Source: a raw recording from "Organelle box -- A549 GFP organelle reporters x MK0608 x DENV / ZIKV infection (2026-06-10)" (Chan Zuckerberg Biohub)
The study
Live A549 human lung adenocarcinoma cells carry a GFP organelle marker and an mCherry virus reporter, and are filmed with or without dengue or Zika virus, with the antiviral MK-0608 (blocks viral genome replication) or its solvent DMSO. From general knowledge, not the record: such sensors are anchored in the endoplasmic reticulum and move into the nucleus once cut by the viral protease.

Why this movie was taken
One field of many in a systematic collection, not chosen for what it shows. It is from the uninfected arm with 30 µM MK-0608; no virus was added. Top left: GFP-SEC61B (endoplasmic reticulum), archive's maximum projection, which may not span the full cell depth. Top right: label-free phase, one plane. Bottom left: mCherry reporter pAL40 (dengue sensor). Bottom right: merge, GFP green, mCherry magenta. Spinning-disk confocal, 0.352 µm per pixel. Four frames, at 0, 6, 12 and 18 h after the first; cells can move, divide or detach unseen between them. Fixed contrast, gamma 0.7; brightest parts can saturate. No correction for bleaching, drift or focus. Drug addition time is not stated.

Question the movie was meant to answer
In uninfected cells with MK-0608, where are the ER marker and the dengue sensor, and do they or the cells change over 18 h?

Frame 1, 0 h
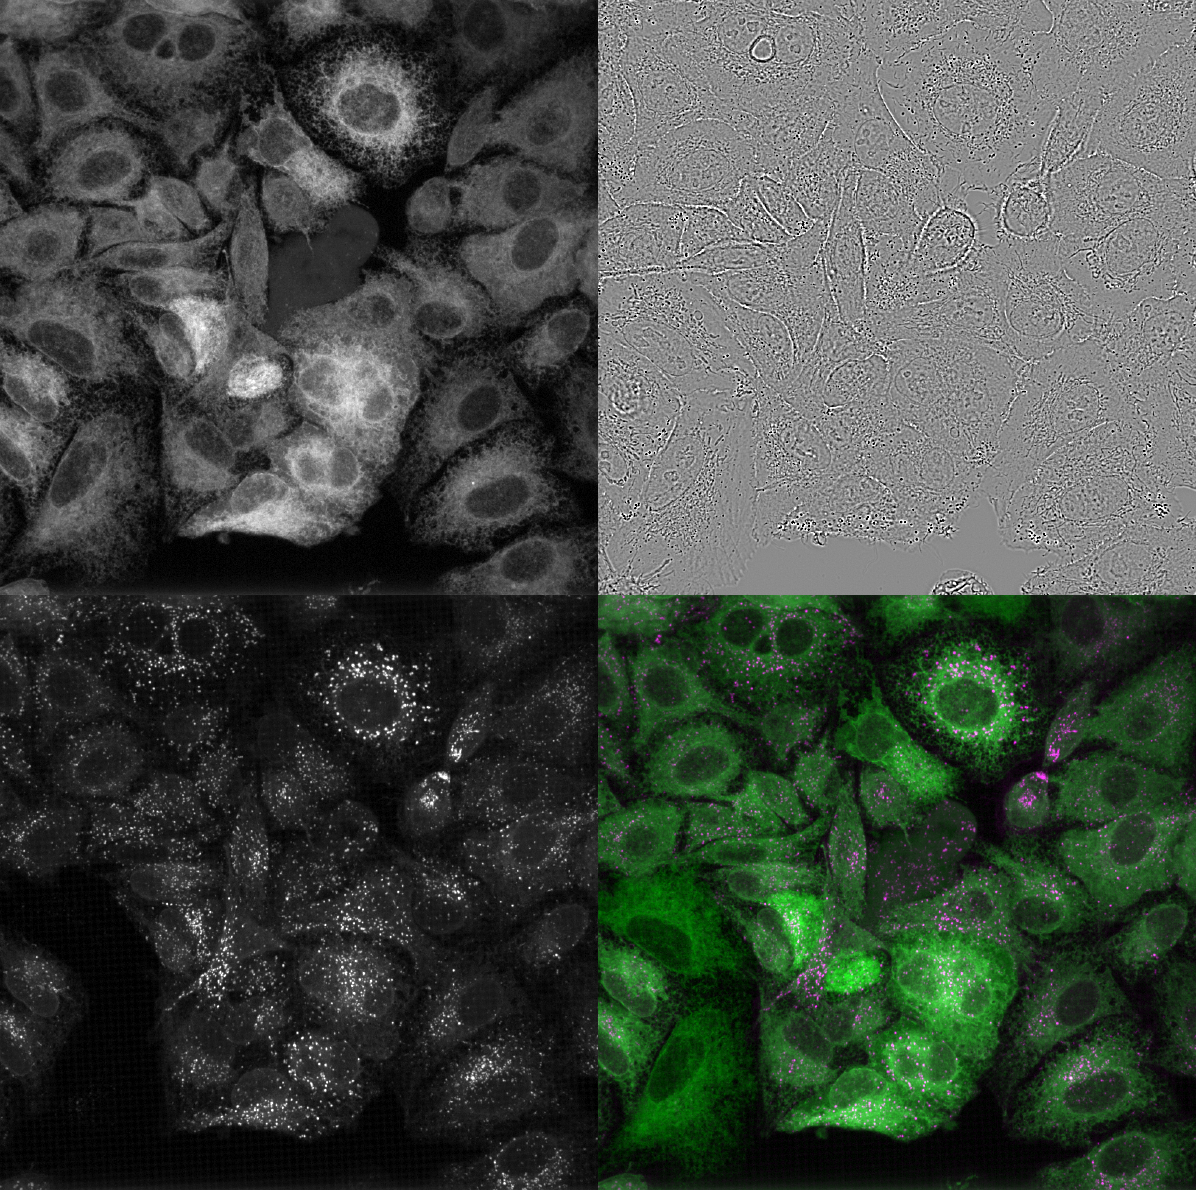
These A549 cells form a nearly confluent epithelial sheet, and with no virus added they provide a baseline for how the sensor and the drug behave on their own. SEC61B belongs to the channel that passes new proteins into the endoplasmic reticulum (ER), so GFP-SEC61B outlines that organelle. Sensors of this type are generally held at the ER until viral protease frees a fragment that enters the nucleus (a comparable reporter: PMC9640912). MK-0608, a nucleoside analogue, stops viral RNA synthesis; here it has no viral target, so later changes would point to drug effects, culture ageing or sensor leakiness.

The ER looks intact: it is dense around nuclei, opens into a fine network at cell margins, and leaves nuclei dark. Marker level varies widely between cells. One central patch has only a weak, smooth signal without an ER network, probably from cells that express little or no marker. It holds at least two cells: a flat one and, at its tip, a rounded one in phase, whose dark central bar in both markers suggests chromosomes lined up for division.

The sensor sits mainly in cytoplasmic puncta. A faint haze between them follows the ER texture, as expected for intact sensor, and no nucleus fills. The puncta do not trace the ER network; they may be lysosomes, where mCherry stays fluorescent (PMC3931630), or aggregates. Two large cells at the left carry the ER marker but almost no sensor, so they could not report cleavage. Several cells appear to have two nuclei, and two slender or rounded neighbours hold dense sensor clumps.

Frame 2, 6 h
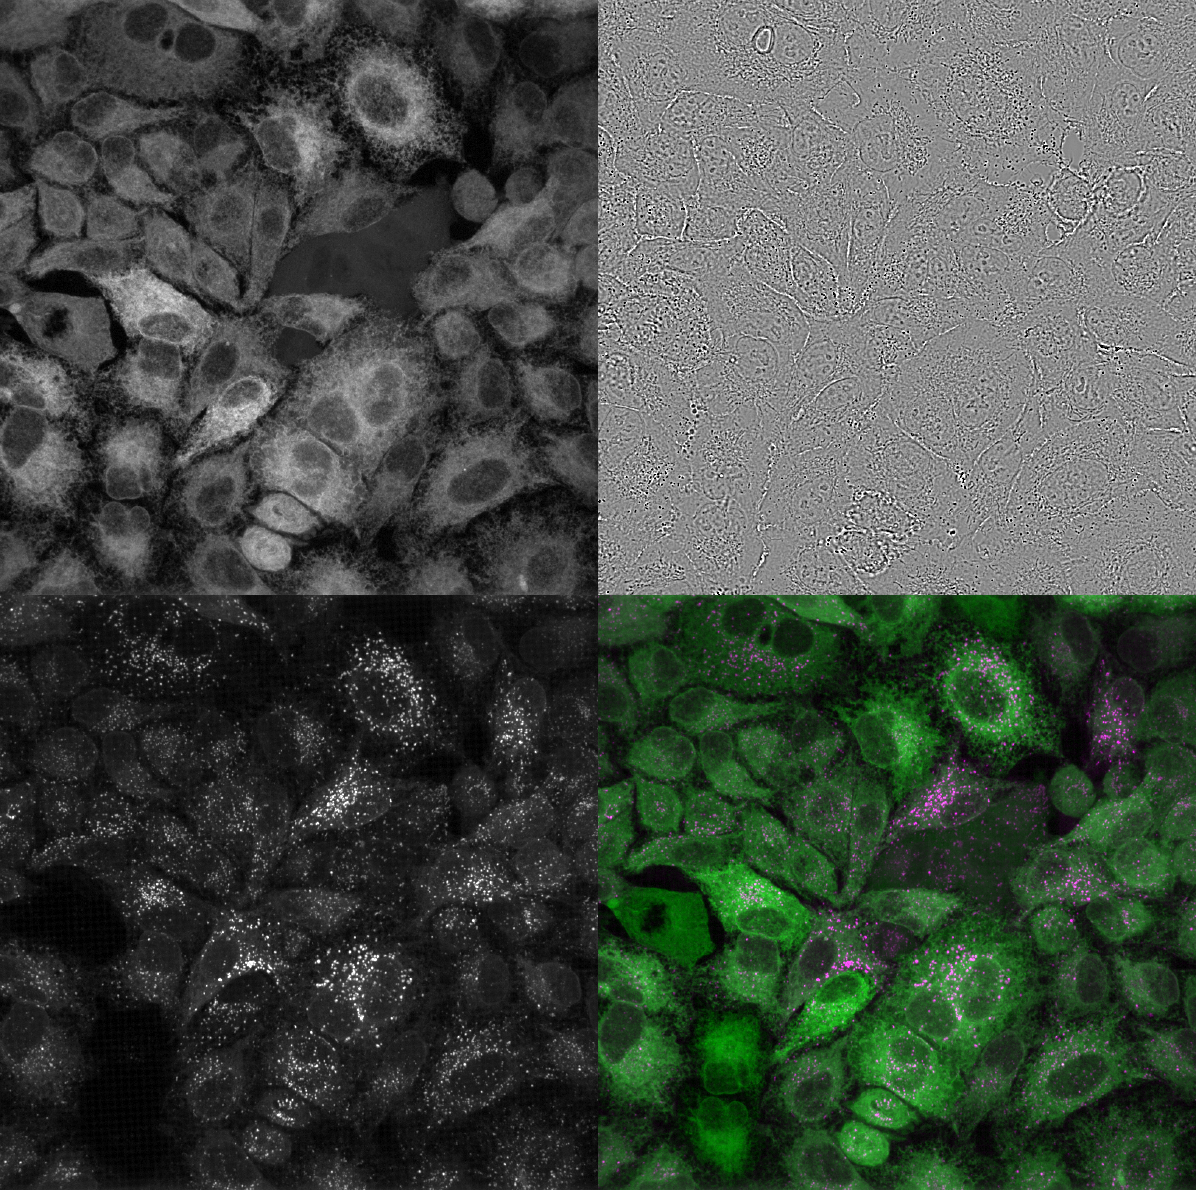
The sheet is still growing and rearranging under MK-0608, with no sign that the sensor is being cleaved. Cells have spread over the whole bare strip at the lower edge, about 1,500 µm² at 0 h, and small cells are more numerous, consistent with division as well as migration. Two pairs of small rounded cells in contact, one near the lower edge and one beside the weakly marked patch, look like sisters that have just divided. Where one large sensor-negative cell lay, two smaller ones sit with nuclei close together and facing; both lack sensor, so they are probably its daughters. Its sensor-negative neighbour has drawn in from its neighbours, with smooth ER marker around a ragged dark patch that lacks a nuclear rim. It is probably in mitosis, when the ER is kept out of the spindle and chromosome region (PMC9066052), though stress is possible.

The sensor remains in cytoplasmic puncta without nuclear filling. Puncta are coarser in the large central binucleate cell, averaging about 1.5 times their earlier area while the rest of the field is unchanged, which could reflect fusion or clustering of lysosomes or aggregates. Interphase ER elsewhere keeps its network and nuclear rims.

The weakly marked patch has spread and now shows several dark nuclear outlines, including a close pair, so it holds several cells; division of its rounded member may have added to them.

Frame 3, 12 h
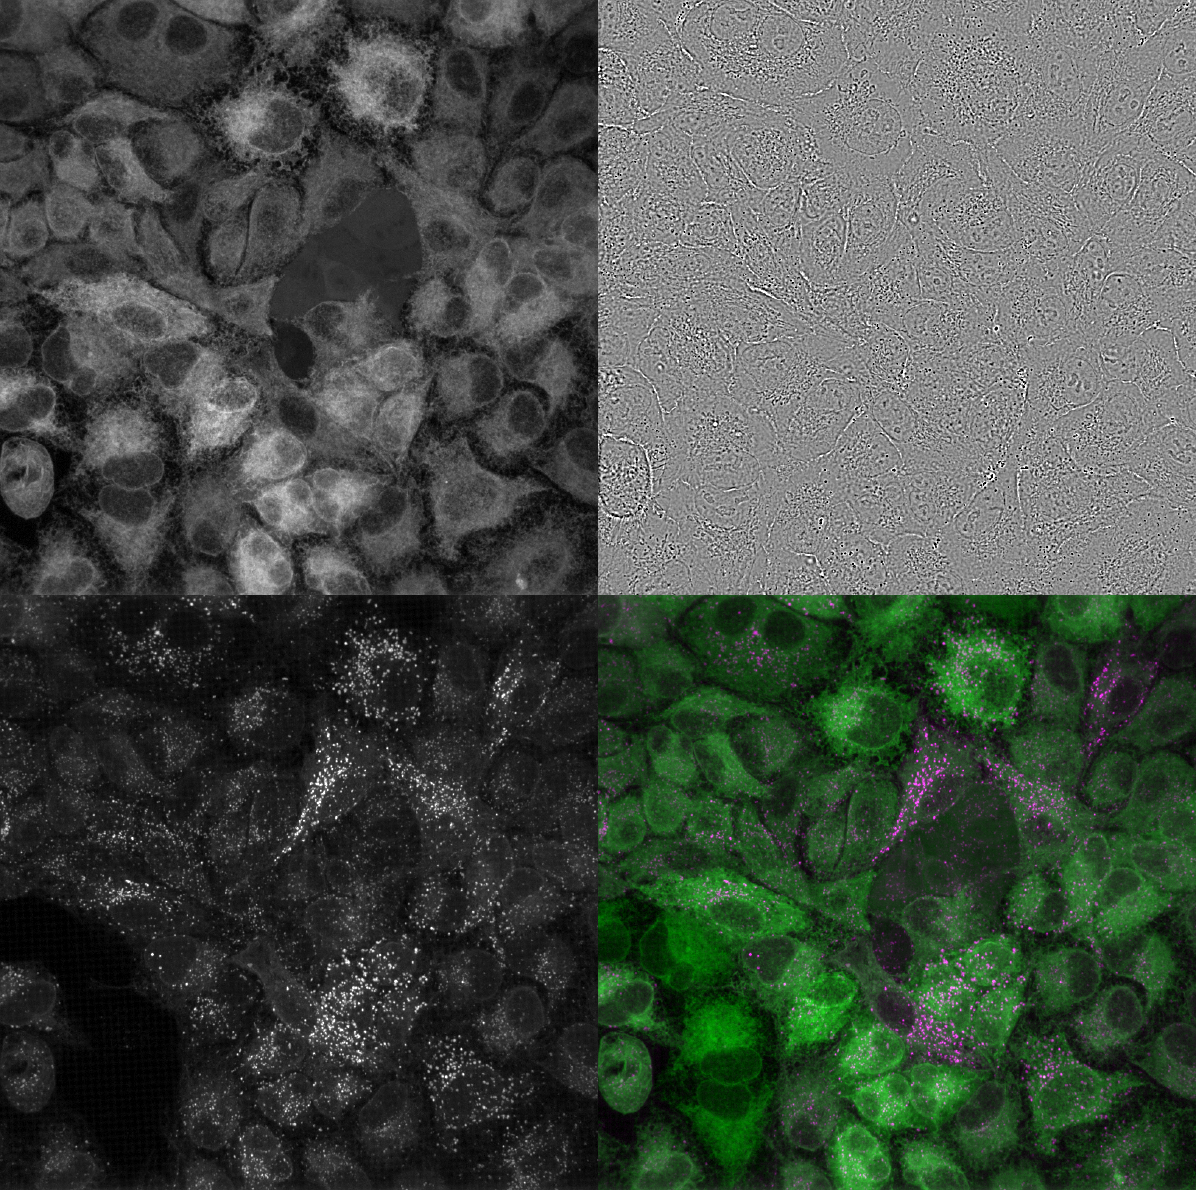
The A549 cells are still cycling under MK-0608, and the sensor remains uncleaved by this readout. The compact sensor-negative cell's region now holds two cells with smooth nuclear rims, both without sensor, which supports mitosis over lasting stress. One has a large indented nucleus beside a much smaller one, perhaps from uneven chromosome segregation or simply a lobed nucleus.

Near the lower edge, the rounded pair has given way to flatter small cells with lobed nuclei, probably the same cells respreading after division. The pair beside the weakly marked patch is also gone, spread cells lie there, and the small openings around it have closed. At the left edge a newly rounded cell wraps its ER in concentric layers around an irregular dark centre, as expected when mitotic chromosomes exclude the ER. Its sensor haze follows those layers closely and also spares the centre, so part of the sensor probably sits in the ER membrane.

The weakly marked patch has internal brightness steps and more than one nucleus, so it is several abutting or overlapping cells. The area of the large central binucleate cell now holds at least two smaller bodies separated by ER-poor clefts, with more puncta spread more widely. Division or overlapping neighbours could explain this; the puncta remain as coarse as at 6 h, so the coarsening has not reversed. Sensor-negative cells stay negative, and no interphase nucleus fills with mCherry.

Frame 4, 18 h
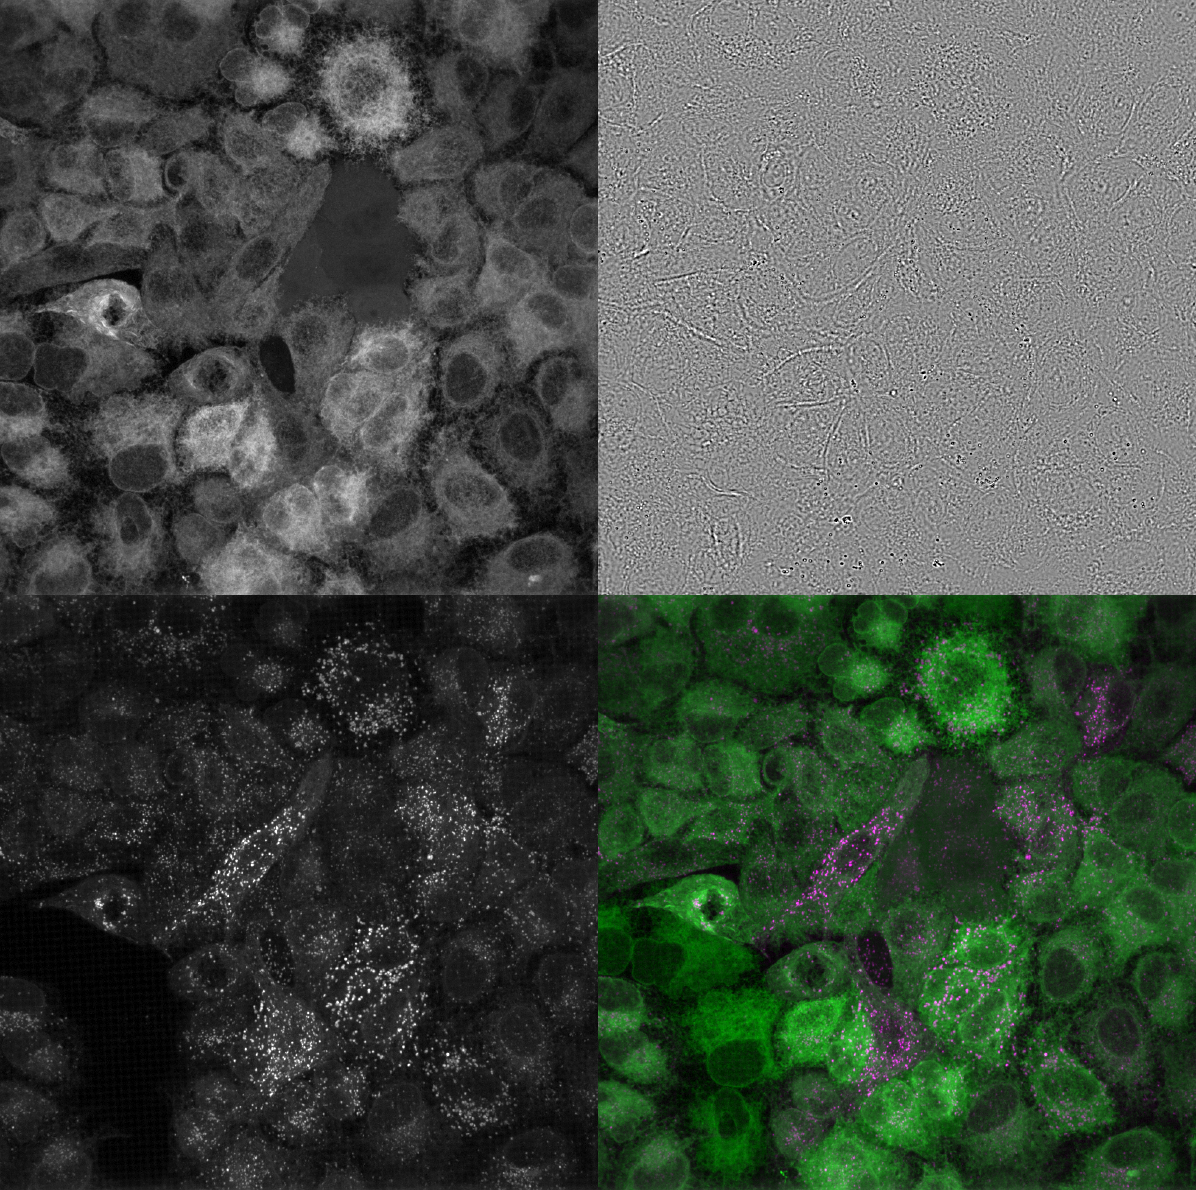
The A549 sheet is still turning over under MK-0608, with no sign of sensor cleavage. The rounded cell at the left edge is gone and smaller ER-marked cells with smooth nuclei occupy its area, fitting completed division. Two other cells now wrap condensed ER around ragged dark centres, probably chromosomes in mitosis. One is tapered and appears to be the broad, bright-ER cell of 12 h, now drawn in beside a newly opened gap. The compact cells at 6 and 12 h also lay beside gaps, so the gap fits mitotic retraction; its unusually bright ER and the sensor clumps packed around its centre leave stress or early death possible, and no later frame can settle it. Near the top, three small cells with bright ER and lobed or divided nuclei stand where one large bright cell lay below another at the edge. Two may be its daughters, and the third may come from the edge cell.

A sensor-rich cell beside the weakly marked patch has become spindle-shaped, suggesting migration through the crowd.

mCherry stays in cytoplasmic puncta, with haze over nuclei no stronger than in the surrounding cytoplasm in most cells, and sensor-negative cells remain negative. Over 18 h, cells rearrange and probably divide, while interphase ER and sensor location stay essentially unchanged; without a DMSO comparison, subtler drug effects remain open.

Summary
These uninfected A549 cells form an epithelial sheet that keeps growing while the dengue sensor stays unspent. SEC61B sits in the ER membrane, where new proteins enter, so it outlines perinuclear ER, peripheral network and nuclear rims in interphase cells at every time point. The sensor, which should enter nuclei only after viral protease cuts it, stays in cytoplasmic puncta over a faint haze.

At 0 h the sheet has a bare lower edge, and a rounded, weakly marked cell is probably dividing. By 6 h cells cover the edge, two rounded pairs look newly divided, and two smaller cells replace one large sensor-negative cell. At 12 h a rounded cell wraps its ER around a dark centre, probably chromosomes; by 18 h smaller cells occupy its area. At 18 h two more cells look mitotic, though one, with very bright ER, may be dying.

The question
The movie answers partly. All four frames place the ER marker in the interphase network and nuclear rims, and the sensor in cytoplasmic puncta without interphase nuclear filling. The sensor haze over sampled nuclei is typically 0.7 to 0.9 times that of nearby cytoplasm; in a companion dengue-infected DMSO field the same measure reaches about 20 by the last frame, so cleavage on that scale would have been obvious here. A small leak could still hide in the haze. The cells do change: they spread, round up and probably divide in every interval.

This movie cannot say whether MK-0608 alters growth or the ER, because drug timing is unknown and it contains no DMSO arm. Companion uninfected DMSO fields from one well also close their gaps and show mitosis-like ER and lobed nuclei, so none of these needs the drug, but rates were not compared. Six-hour gaps hide the divisions themselves, sensor-negative cells cannot report, and small intensity changes are unreliable without bleaching correction.

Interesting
1. Sensor loss appears heritable. Two sensor-negative cells at 0 h become a patch of about four, all keeping the ER marker. Silencing or loss of the sensor gene could explain this (lineage fairly likely, cause unknown). Frequent imaging, sorting and PCR for the transgene would test it.

2. The sensor may have two pools. Its haze follows fine ER texture across the field and closely matches the layered ER of the rounded cell at 12 h, while puncta do not trace ER. Sensor-negative cells with strong GFP stay dark, arguing against bleed-through. The haze is probably intact ER-held sensor, and the puncta may be mCherry surviving in lysosomes (fairly high confidence for two pools, low for lysosomes). LAMP1 staining and blots for intact sensor would help.

3. Large binucleate cells may differ in fate. The one at the upper edge keeps two nuclei through 18 h, while the central one's area is split into smaller bodies at 12 h and holds three nuclei at 18 h. Its puncta were coarser from 6 h on. Multipolar division is possible, as is overlap (low confidence). A DNA dye with frames every few minutes would decide.

